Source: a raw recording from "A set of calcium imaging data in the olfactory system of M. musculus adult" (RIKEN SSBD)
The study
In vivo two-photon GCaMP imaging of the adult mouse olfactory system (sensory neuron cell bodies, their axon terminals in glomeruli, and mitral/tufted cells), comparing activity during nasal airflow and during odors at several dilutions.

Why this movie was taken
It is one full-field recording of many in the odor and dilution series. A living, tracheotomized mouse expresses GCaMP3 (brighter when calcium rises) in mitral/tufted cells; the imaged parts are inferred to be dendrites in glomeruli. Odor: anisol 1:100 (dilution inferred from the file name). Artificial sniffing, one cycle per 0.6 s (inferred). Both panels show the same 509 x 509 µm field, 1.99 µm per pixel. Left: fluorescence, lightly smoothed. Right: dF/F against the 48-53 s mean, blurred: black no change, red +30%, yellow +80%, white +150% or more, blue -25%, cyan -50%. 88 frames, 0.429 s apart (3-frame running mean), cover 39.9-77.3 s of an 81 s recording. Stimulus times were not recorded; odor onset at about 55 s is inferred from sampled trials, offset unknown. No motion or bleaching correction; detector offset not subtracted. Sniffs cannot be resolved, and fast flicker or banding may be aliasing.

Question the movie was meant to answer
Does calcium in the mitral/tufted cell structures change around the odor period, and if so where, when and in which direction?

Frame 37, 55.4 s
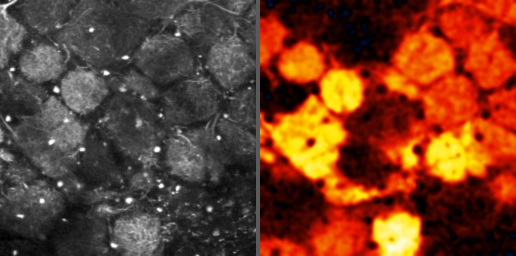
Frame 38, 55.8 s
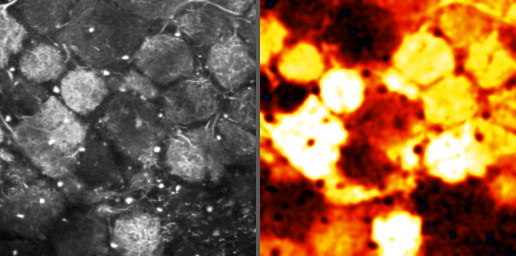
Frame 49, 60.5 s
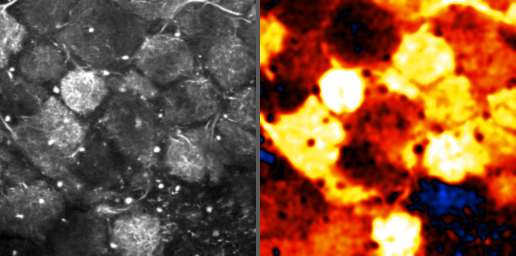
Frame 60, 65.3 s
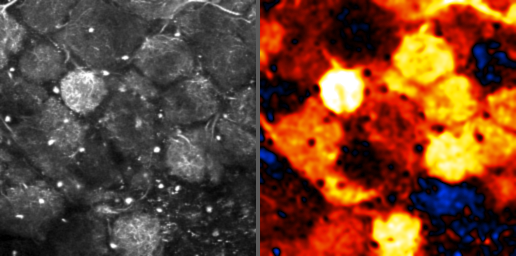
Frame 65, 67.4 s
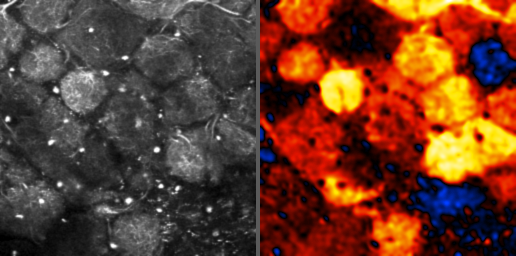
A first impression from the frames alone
A nearly pure offset responder: weak during odor, over 100% after it. Seen: this glomerulus is only weakly raised through most of the odor period (56.7-66.6 s). It brightens at 67.4 s, reaches roughly 100% or more at 68.3 s, and fades over about 7 s. Unlike the small round one, it lacks a comparably strong onset peak, so adaptation followed by recovery does not explain it easily. Inference: it may be held down by inhibition throughout the odor, or its receptor may be so sensitive that its axons block almost at once. A glomerulus whose main signal is odor removal would be a distinct output class.

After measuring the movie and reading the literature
Glomerulus lights up when the odor stops
In three of three recordings of one odor at one strength, in one mouse, one cluster of output-neuron branches in the olfactory bulb stayed almost silent while the odor was on and more than doubled in brightness just as its neighbors' signals collapsed; the cause is not known.

What causes this response is untested. The deciding tests, weaker dilutions, imaging of the sensory axons and odor-free valve switching, could not be run on the files available. What follows concerns one glomerulus in one mouse at one odor dilution.

Mitral and tufted cells send dendrites into single glomeruli, so a glomerulus here shows the output side of one receptor channel. When anisole arrives near 55 s, most of the field lights up. One glomerulus at the top edge, left of center, hardly does; it lights up when the odor ends.

This holds in 3 of 3 trials: odor-period maxima of 0.20, 0.11 and 0.14 dF/F, offset peaks of 1.62, 1.24 and 1.35. The rise coincides, within about one frame, with the fall of a sustained neighbor, and half the signal is gone by 73.0 s. Of 20 outlined regions it is the only one with an offset peak more than three times its odor response in every trial. Two edge glomeruli have larger offset than odor peaks but respond strongly to both. So this is one case, not a demonstrated class.

Could processing have made it? The running mean blurs timing by about a frame, but undoing it leaves nothing above about 0.2 at onset, while the same step recovers peaks of 1.3-2.3 in the small round glomerulus below. Drift is under 0.4 pixel and no target pixel is saturated. The part outside the field is unseen. The early odor-period signal looks borrowed: it weakens toward the glomerulus center and does not follow its dendrites.

Not everything fits near-silence. After removing borrowed light, a small signal of 0.05-0.10 appears at 64-66.5 s, before the neighbors fall. That suggests slow recovery during the odor, but the correction is approximate.

I lean slightly to a sensory-side cause: a sensitive channel silenced by strong odor that recovers as odor washes out. The round glomerulus below, with onset, collapse and offset peaks, looks like a slower version, and the long tail fits lingering odor. Against it, no onset flash is seen. Inhibition by neighbors and release is nearly as likely: the timing fits, but no dip beyond -0.04 is found, although dips of -0.2 to -0.35 are measured elsewhere in the field. A valve artefact is unlikely but uncontrolled.

Offset responses are known: in single juxtaglomerular neurons (PMC3578271), and as mitral/tufted signals for falling concentration (PMC6397952). What is left is a whole mitral/tufted glomerulus doing so; I read only passages, so novelty is provisional. The probable source, Iwata 2017, could not be opened, and its Figure S4 may plot these trials.

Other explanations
1. Inhibition driven by active neighbors, then release, with or without rebound (about 40%). For: the rise coincides with the neighbors' fall; other regions go below baseline in 3 of 3 trials (top right -0.30 to -0.35, 'blue' -0.21 to -0.29), so negative signals are detectable in this field. Against: the target has no dip beyond about -0.04 even after spill-over correction, though low resting calcium could hide inhibition; a seconds-long tail is long for simple rebound.
2. Receptor-level inhibition of the sensory neurons with post-odor recovery, or a contaminant or residual at washout (about 10%). Untested.
3. Valve, pressure or airflow step at offset (about 4%). Against: the opposite step at onset gives almost nothing in the target and regions differ in sign. No odor-free control.
4. Motion, focus, saturation, spill-over or averaging artefact (under 1%): excluded for the offset surge by checks.

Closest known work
Nearest opened: PMC3578271 (Homma 2013; passages): two-photon imaging of mouse juxtaglomerular neurons; some respond at odor offset, with latency following stimulus duration. Same: offset-locked calcium rise in the glomerular layer without an onset response. Differs: single juxtaglomerular cells with synthetic dyes. Left as new: the same behavior across one whole glomerulus of M/T dendrites, at one odor and dilution.
PMC6397952 (2019; passages): M/T spiking selective for concentration increments or decrements, likened to ON and OFF. Differs: spikes, concentration steps, not glomerular imaging.
PMC11908152 (2025 preprint; passages): more sensitive M/T glomeruli lose output as concentration rises, modelled by inhibition. Relevant to silence at 1:100; no offset peak in the passages read.
PMC8059884 (2021; passages): diverse glutamate time courses onto M/T dendrites; offset-only responses not described in the passages read.
PMC3610170 (passages): apparent offset responses from sniff bursts in awake mice; here sniffing is inferred to be artificial and fixed.
PMC4585128: no match for offset terms. PMC5890244 (passages): only first-sniff responses analysed.
Post-odor 'afterimage' work in M/T cells is recalled from memory and was not tested.

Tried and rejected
Brief onset peak hidden by the running mean: rejected above about 0.2 dF/F per raw frame. Early odor-period signal as the target's own: not needed, it fits spill-over. Complete silence until offset: not supported, a small own signal probably creeps up late in the odor. Inhibition below baseline: not seen. A class of many pure offset glomeruli: not seen, 1 of 20 regions. Drift, saturation, global brightness change: rejected. Single-trial oddity: rejected, 3 of 3. Sensitive-input block versus inhibition gate: not separable without dilutions or axon imaging.

